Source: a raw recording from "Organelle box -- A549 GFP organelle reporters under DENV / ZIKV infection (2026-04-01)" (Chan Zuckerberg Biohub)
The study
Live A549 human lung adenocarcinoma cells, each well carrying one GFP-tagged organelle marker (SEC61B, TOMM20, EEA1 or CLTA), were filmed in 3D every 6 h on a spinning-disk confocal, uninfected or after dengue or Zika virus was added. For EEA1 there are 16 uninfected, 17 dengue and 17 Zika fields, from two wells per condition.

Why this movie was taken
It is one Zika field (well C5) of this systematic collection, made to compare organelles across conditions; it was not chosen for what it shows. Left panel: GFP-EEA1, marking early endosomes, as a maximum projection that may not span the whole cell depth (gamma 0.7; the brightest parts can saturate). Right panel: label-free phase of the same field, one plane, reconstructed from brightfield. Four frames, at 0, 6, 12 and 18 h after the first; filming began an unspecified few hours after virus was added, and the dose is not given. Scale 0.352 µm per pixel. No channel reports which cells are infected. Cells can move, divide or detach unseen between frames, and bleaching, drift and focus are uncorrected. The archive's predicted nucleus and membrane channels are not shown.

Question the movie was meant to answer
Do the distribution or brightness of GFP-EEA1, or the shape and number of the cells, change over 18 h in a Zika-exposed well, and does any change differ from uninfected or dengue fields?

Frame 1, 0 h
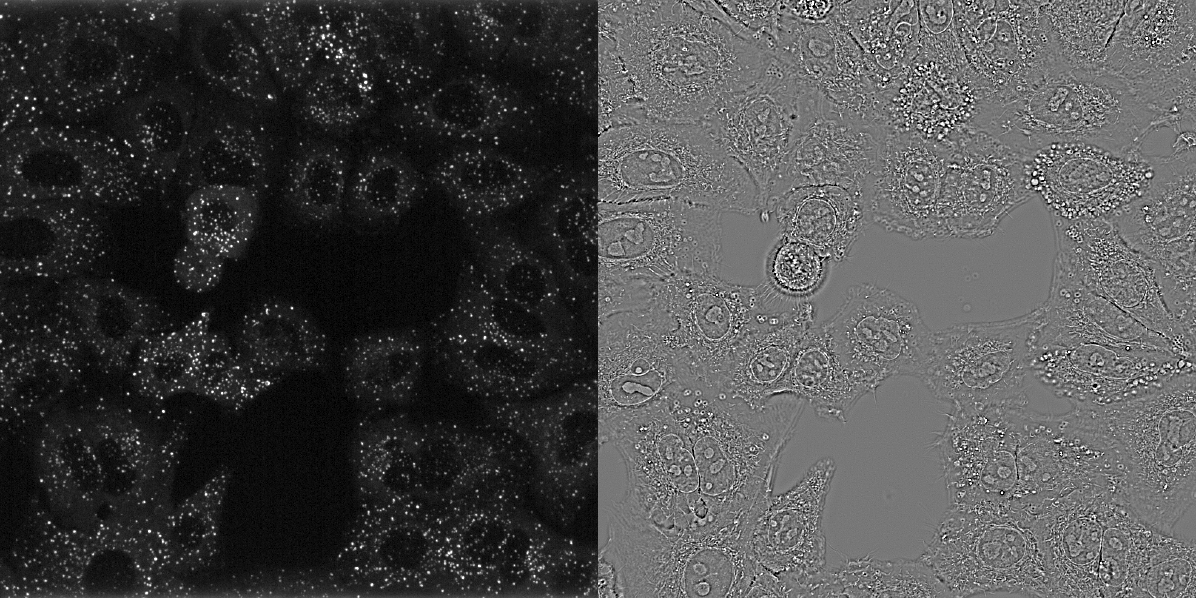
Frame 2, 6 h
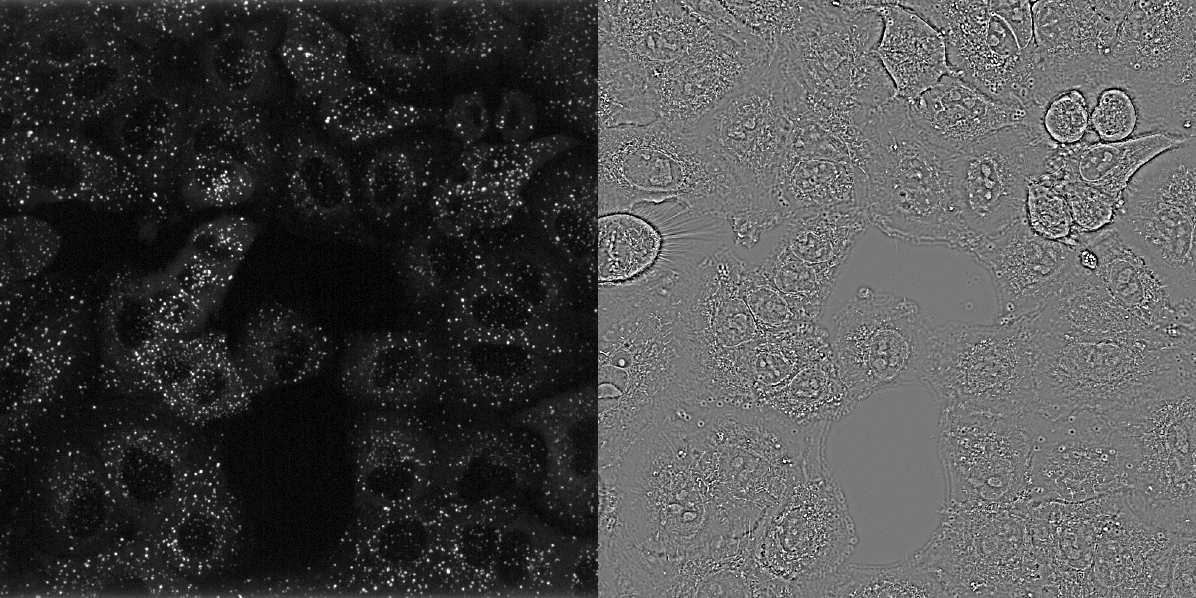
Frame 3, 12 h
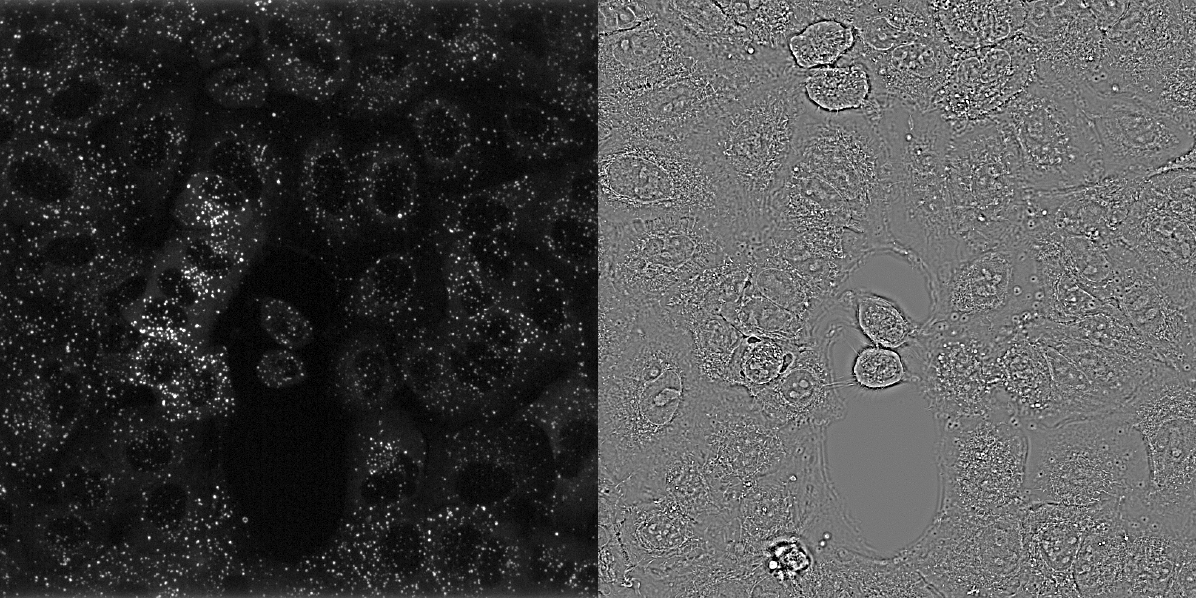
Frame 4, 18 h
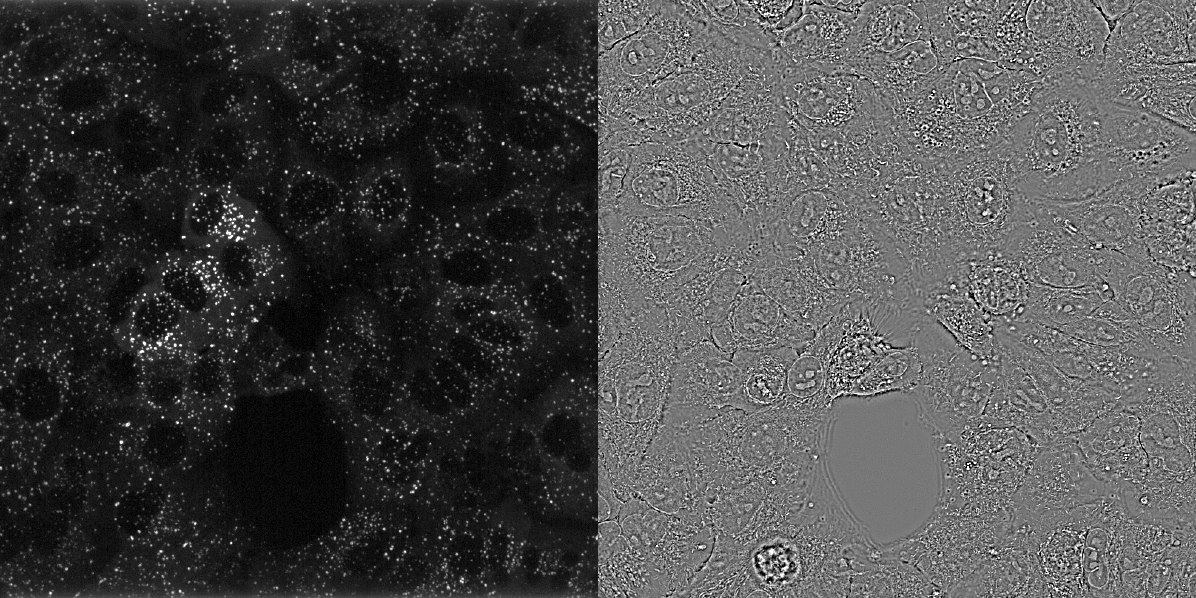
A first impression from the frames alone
The bright cluster looks like two populations: a persistent high-haze group, possibly a clone, and a dense but low-haze group that loses the state. Frames: the upper cells combine a raised cytosolic GFP-EEA1 haze with one-sided puncta crowding in every frame. About two such cells at 0 h, one of them a compact sphere, become about four by 6 h and remain about four. The cells below them have many bright puncta through 12 h but little added haze, and two nuclei at that place at 18 h have ordinary puncta. Inference: the upper group may descend from one or two high expressors that divided, with marker level inherited and excess EEA1 tethering or clustering endosomes. The lower group would need another cause, such as cell shape, physiology or infection. The earlier notes treat them mainly as one cluster. Six-hour gaps prevent lineage proof.

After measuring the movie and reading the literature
Small patch of brighter marker cells, possibly related
In one Zika-exposed field, a patch that counts two and later four neighbouring cells has unusually high endosome-marker signal at all four time points, which is most simply explained by a few high-expressing cells that may be one family; the two cells below are intermediate rather than a separate class.

The tests that would settle this finding cannot be run: six-hour gaps prevent lineage tracing, there is no infection reporter, and no z-stack or total-EEA1 measure is available. Two tests that could be run went against it. One-sided puncta crowding is not unusual: 1 of 14 upper cell-frames exceeds the median of other nuclei in ring anisotropy. Haze does not form two classes: other cells make one peak with a tail, 6 of 94 values reach the upper group's range, and the lower pair overlaps the upper cells at 0 and 6 h.

What remains is a genuinely brighter patch. With gamma undone and puncta masked, two cells at 0 h and four at each later time have cytosolic GFP-EEA1 of 0.068-0.086 against field medians of 0.049-0.054; 14 of 14 cell-frames are at or above the 94th percentile. These are repeats of two to four cells. Their puncta are also brighter. The hazy area grows 2.3-2.4-fold at four thresholds while whole-field signal rises 7%, as expected if the cells grow or divide at a kept marker level, though cells joining would look the same. The round 0 h cell looks mitotic and rounding alone does not make haze: two of two rounded cells at 12 h are dim.

The lower pair is intermediate, drifting from the 88th-96th percentile at 0-6 h to the 71st at 18 h, with dimmer puncta at the end. Position and nucleoli suggest the same cells, but identity, height and visible area changed or are unknown, so loss of a state is unproven.

Could the imaging produce this? In part. A maximum projection favours tall cells and may miss depth, and puncta blur adds about 0.010 to measured haze. Several upper values fall towards the field with the widest mask. Display gamma was inverted and at most 0.9% of group pixels saturate, so punctum brightness is a lower bound. Projection could fully explain the lower pair's drop; it less easily explains a sharp-edged haze kept through spreading.

Elsewhere, 0 of 5 movies repeats the cluster and 2 of 5 hold a related hazy cell: one in the same well and one dengue cell whose haze declined. Three movies have none above 0.072.

No paper accompanies the record. Family-shared expression is known, as are EEA1's cytosolic cycling and the effects of its overexpression. I conclude expression heterogeneity, possibly one family: an ordinary confounder worth controlling for when endosome brightness is compared between conditions.

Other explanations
(1) Cell height or rounding. Seen against: 2 of 2 rounded cells at 12 h have low haze (0.031) and the hazy area grows 2.3x or more without loss of haze. Untested: actual height. 15% for the upper group; more for the lower pair.
(2) Puncta blur. Contributes about 0.010 of the roughly 0.025 excess; as the whole cause 10%, since sharp-edged haze is visible in puncta-free cytoplasm.
(3) Zika infection raising EEA1. For: both strong cases in well C5. Against: present at 0 h, few cells, 0 nuclei above 0.072 in the one C6 field. No infection reporter. 7%.
(4) Unrelated hazy cells joining. Cannot be excluded with 6 h gaps; 40% that at least one of the four is not a descendant.
(5) True loss of a dense-puncta state in the lower pair. For: similar position and prominent nucleoli, puncta below field median at 18 h. Against: identity unproven, one cell raised at 12 h, projection depth unknown, polygon area halves. 25%.
(6) Projection or display (max projection, gamma): see full report.

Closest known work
Nearest opened: PMC6418128. Mouse ES sister cells correlate in transcription and mothers pass mean activity to daughters; it cites protein memory of 1-3 cell cycles in H1299 lung carcinoma cells (Sigal 2006, not opened). Same: level shared in families. Differs: real lineage tracking, transcription reporter, not EEA1. Left as new: only one untracked example with GFP-EEA1 in A549.
PMC3673817 (opened): wild-type EEA1 overexpression in COS7 causes endosome clustering and enlargement. Same: excess EEA1 with brighter endosomes. Differs: fixed transfected cells; clustering was not confirmed here.
PMC7194439 (opened): EEA1 cycles between cytosol and membrane, sites usually occupied, vesicles juxtanuclear; HeLa, some A549. Makes cytosolic excess expected. No clones, no virus.
PMC2679017 (opened): heritable GFP transgene heterogeneity in tobacco cells.
PMC6630673, PMC7069030: search openings only, not opened; Zika entry.

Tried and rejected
Unmasked percentile haze was contaminated by crowded puncta and bright top/bottom borders; replaced by puncta-masked haze. Two polarity measures were tried; neither supports unusual one-sided crowding, and the second came out opposite. Neither was validated on a cell polarised by design, and auto-detected reference centres may be off-nucleus, which would raise reference anisotropy. Phase-correlation drift gave implausible 90-190 px shifts and was discarded; cells were matched by position and appearance. Automatic nuclei are incomplete (7-46 per frame across movies), so percentiles are approximate. Haze and puncta load correlate weakly over other cells (rho 0.30, n=587).

